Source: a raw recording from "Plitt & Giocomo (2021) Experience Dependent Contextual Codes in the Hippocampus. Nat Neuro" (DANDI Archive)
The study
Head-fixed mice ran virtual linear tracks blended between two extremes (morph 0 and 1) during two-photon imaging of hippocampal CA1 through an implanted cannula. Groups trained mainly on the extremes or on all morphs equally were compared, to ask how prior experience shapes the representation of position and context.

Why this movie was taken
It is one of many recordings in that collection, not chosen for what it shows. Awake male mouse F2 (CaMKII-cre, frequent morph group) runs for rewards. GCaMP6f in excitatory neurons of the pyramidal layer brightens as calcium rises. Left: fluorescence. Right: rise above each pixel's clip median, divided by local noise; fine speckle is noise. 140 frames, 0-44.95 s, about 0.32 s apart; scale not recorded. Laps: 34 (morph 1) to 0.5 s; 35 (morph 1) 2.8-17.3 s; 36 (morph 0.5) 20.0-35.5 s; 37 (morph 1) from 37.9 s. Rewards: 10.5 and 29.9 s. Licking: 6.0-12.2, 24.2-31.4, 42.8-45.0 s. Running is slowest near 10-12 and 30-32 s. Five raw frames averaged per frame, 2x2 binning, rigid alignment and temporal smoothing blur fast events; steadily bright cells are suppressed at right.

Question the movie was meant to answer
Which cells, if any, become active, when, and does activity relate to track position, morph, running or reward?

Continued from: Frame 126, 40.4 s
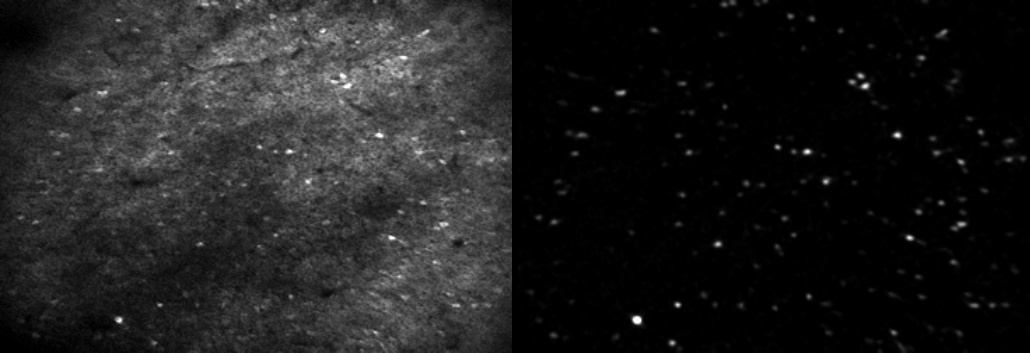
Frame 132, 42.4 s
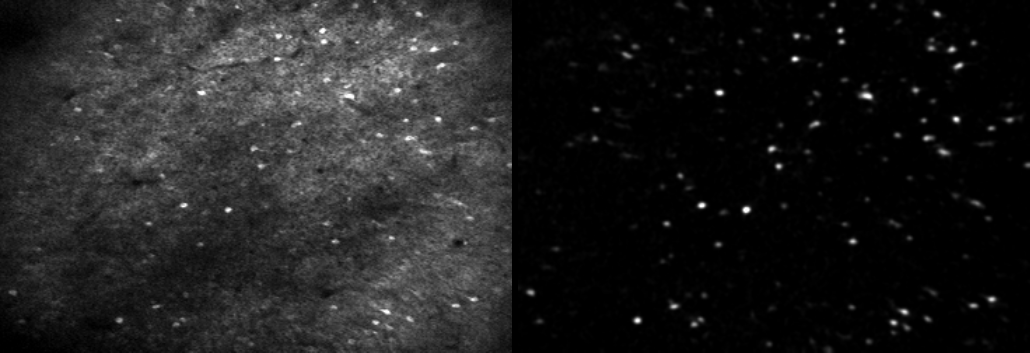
The CA1 population keeps passing activity along as the mouse covers early lap 37, and it recruits more cells in the two seconds before licking begins at 42.8 s. Licking cannot trigger these recruits, though anticipation could. Some recruits return to their lap 35 places: one near the lower edge peaks at about 157 cm against 166 cm, and another, with a broader field, at 173 against 201 cm. Licking began near 160 cm in lap 35 but has not yet begun here, so such cells follow position, or time since lap onset, rather than licking.

The compact trio breaks up: one member is faint by 41.4 s while the others dim over the next second, and an adjacent signal emerges from 42.0 s. Their joint rise therefore did not mean lasting common drive. In a touching pair, activity shifts from one cell to its partner between 41.7 and 42.4 s, consistent with offset firing fields. One brief bout starts at 40.7 s and fades by 42.0 s, whereas the long-firing lower-edge soma stays bright for over two seconds before weakening.

A loose group near the lower edge strengthens from 41.7 s. A similar group appeared just before licking in lap 36, but its cells are almost all different, so the resemblance does not show a shared ensemble for this place or for anticipation.

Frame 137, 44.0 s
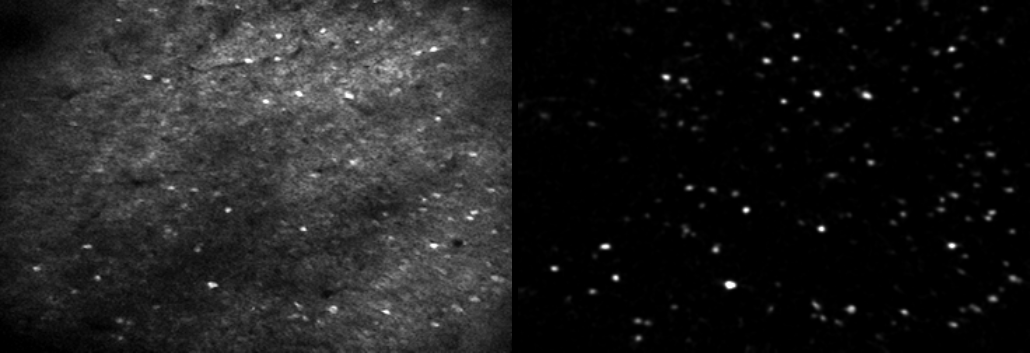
The CA1 population hands over to another sparse set as licking starts at 42.8 s, again without a field-wide surge. Several strong 42.4 s somata fade over about a second, and the loose lower-edge group thins while a nearby soma takes over from 43.0 s. This soma peaks at 43.3 s near 250 cm and has now fired at 238-250 cm on all three laps, in both morphs. Its lag after lick onset was 2.4, 1.3 and 0.5 s, so place, or time since lap onset, explains it and licking does not.

Four other scattered lower-side somata rise together at 43.0-43.3 s, just after lick onset. None of them rose at lick onset in laps 35 or 36, which weakens a simple lick response, although smoothing blurs their exact order. Another soma was already rising at 42.7 s and peaks around 43.0 s, while others become strong only at 43.7 or 44.0 s, so advancing position explains the full spread better than a single lick trigger.

In a touching pair, one cell leads and its partner catches up by 43.7 s, consistent with offset fields. A central soma stays bright throughout, suggesting repeated firing across lick onset. No reward has come, so reward cannot drive any of this.

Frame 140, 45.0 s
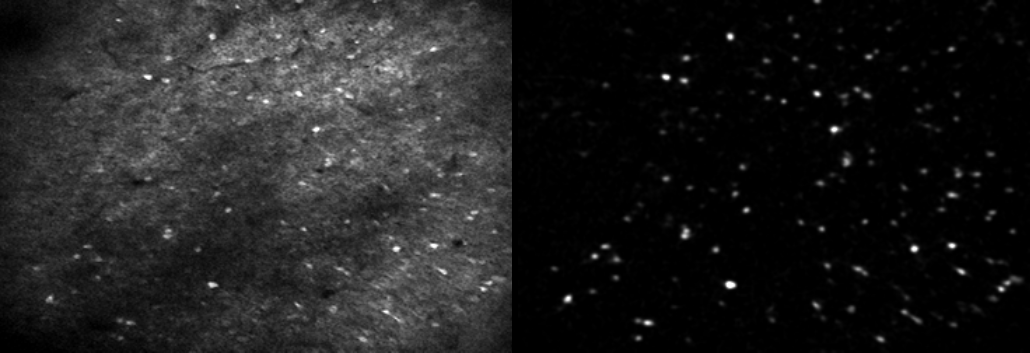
The CA1 population replaces part of its active set once more as the mouse keeps licking in lap 37, before any reward. Three lower-side somata strong at 44.0 s, probably among those that rose after lick onset, dim by 44.6 s. Because licking continues, sustained lick drive explains them poorly; a brief onset response or a passed firing field fits better. Three well-separated somata rise from faint or absent to strong by 44.6 s, while the brightest lower-side soma stays on, probably through repeated firing.

Among the last recruits, two or three are cells that fired around 8.1-8.7 s in lap 35, at about 250 cm; they now fire at about 305-320 cm, roughly two seconds after lick onset both times. Their fields have shifted along the track, so approach or licking may shape some cells that place alone does not explain.

Elongated signals also strengthen near the lower margin, probably processes or obliquely cut cells. Similar ones appeared before reward in lap 36, and the tissue is displaced with licking both times, so a focal change probably contributes. The last two frames are nearly identical, probably from smoothing at the clip's end, so they do not show a stall.

Overall, sparse, staggered firing and a minority of cells returning to the same place fit position best. Reward and licking trigger no field-wide surge. Morph tuning has single-cell candidates but needs more laps.

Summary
CA1 pyramidal neurons act as a sparse relay. At any moment a few scattered cells fire strongly enough to raise calcium while most stay quiet, and the active set keeps changing. Probably CA3 and entorhinal inputs, shaped by inhibition, drive each cell for a limited stretch; GCaMP6f decay then prolongs its signal.

End-of-lap-34 cells (0.0 s) gave way to new cells by 3.6 s, and turnover ran through lap 35. The number of clearly active cells roughly doubled on the approach to the first reward (6.8-8.4 s). As the mouse stopped around the 10.5 s reward, strong firing halved and turnover nearly stalled (11.0-12.3 s), then resumed with running. The relay continued through the gap between laps and into lap 36 (morph 0.5), where some lap 35 cells returned at the same positions (20.4-25.5 s). A dim, widespread group rose at 26.5-27.2 s. Turnover stalled again at 29.9-31.7 s, with active cells falling to about a dozen, then crossed the next gap into lap 37, where a few cells returned again (39.1-43.3 s).

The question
Many scattered cells become active, typically for one to two seconds. Position explains the relay best. Only about 25 cells were clearly active in both lap 35 and lap 36, a tenth of those active in either, but 16 of them peaked within 30 cm of the same place, against about 4 expected by chance. Examples are the central cell at 3.9 and 21.0 s (about 50 cm) and one firing near 245 cm on all three laps. Time since lap onset was matched for many, but one cell peaked at 333-334 cm in both laps, two seconds earlier in the second and on opposite sides of reward (13.3, 28.5 s).

Running sets the pace: the active set changes slowly only when the mouse is slow (11.0-12.3 and 29.9-31.7 s), which argues against a pure clock. Licking onsets (6.0, 24.2, 42.8 s) bring no surge, though more cells are active during the following approach. The cells around the two rewards, at 303 and 375 cm, overlap no more than chance, but one cell fired just before both (10.3, 29.4 s). Morph is only partly addressed: several early-track cells fire in both morphs, one fired near 52-64 cm in both morph 1 laps but not in morph 0.5, and there is only one morph 0.5 lap.

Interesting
Gap activity may remember the track just run. Two somata fired in both gaps after morph 1 laps (1.0-1.6 and 18.1 s), while the mouse ran, but not in the gap after morph 0.5 (36-37.7 s). Confidence is low, as this is one case; many gaps after each morph would test it.

One cell kept its relation to reward rather than to place. In other work, some CA1 fields follow a moved reward while others stay (PMC12229899). Confidence is moderate that this cell moved, low that reward is why, because slowing moved too. Laps with and without reward at fixed positions would separate these.

The tissue deforms slightly, by less than a pixel, with each licking bout. Dim, widespread signals at 10.7-11.0 s come as it relaxes, and those at 26.5-27.2 s at its largest displacement; both occur near 295 cm but in almost entirely different cells. A focal change is therefore a serious explanation for the dim signals, though the in-plane shift is too small to make the bright ones. A structural marker or volume imaging would settle it.

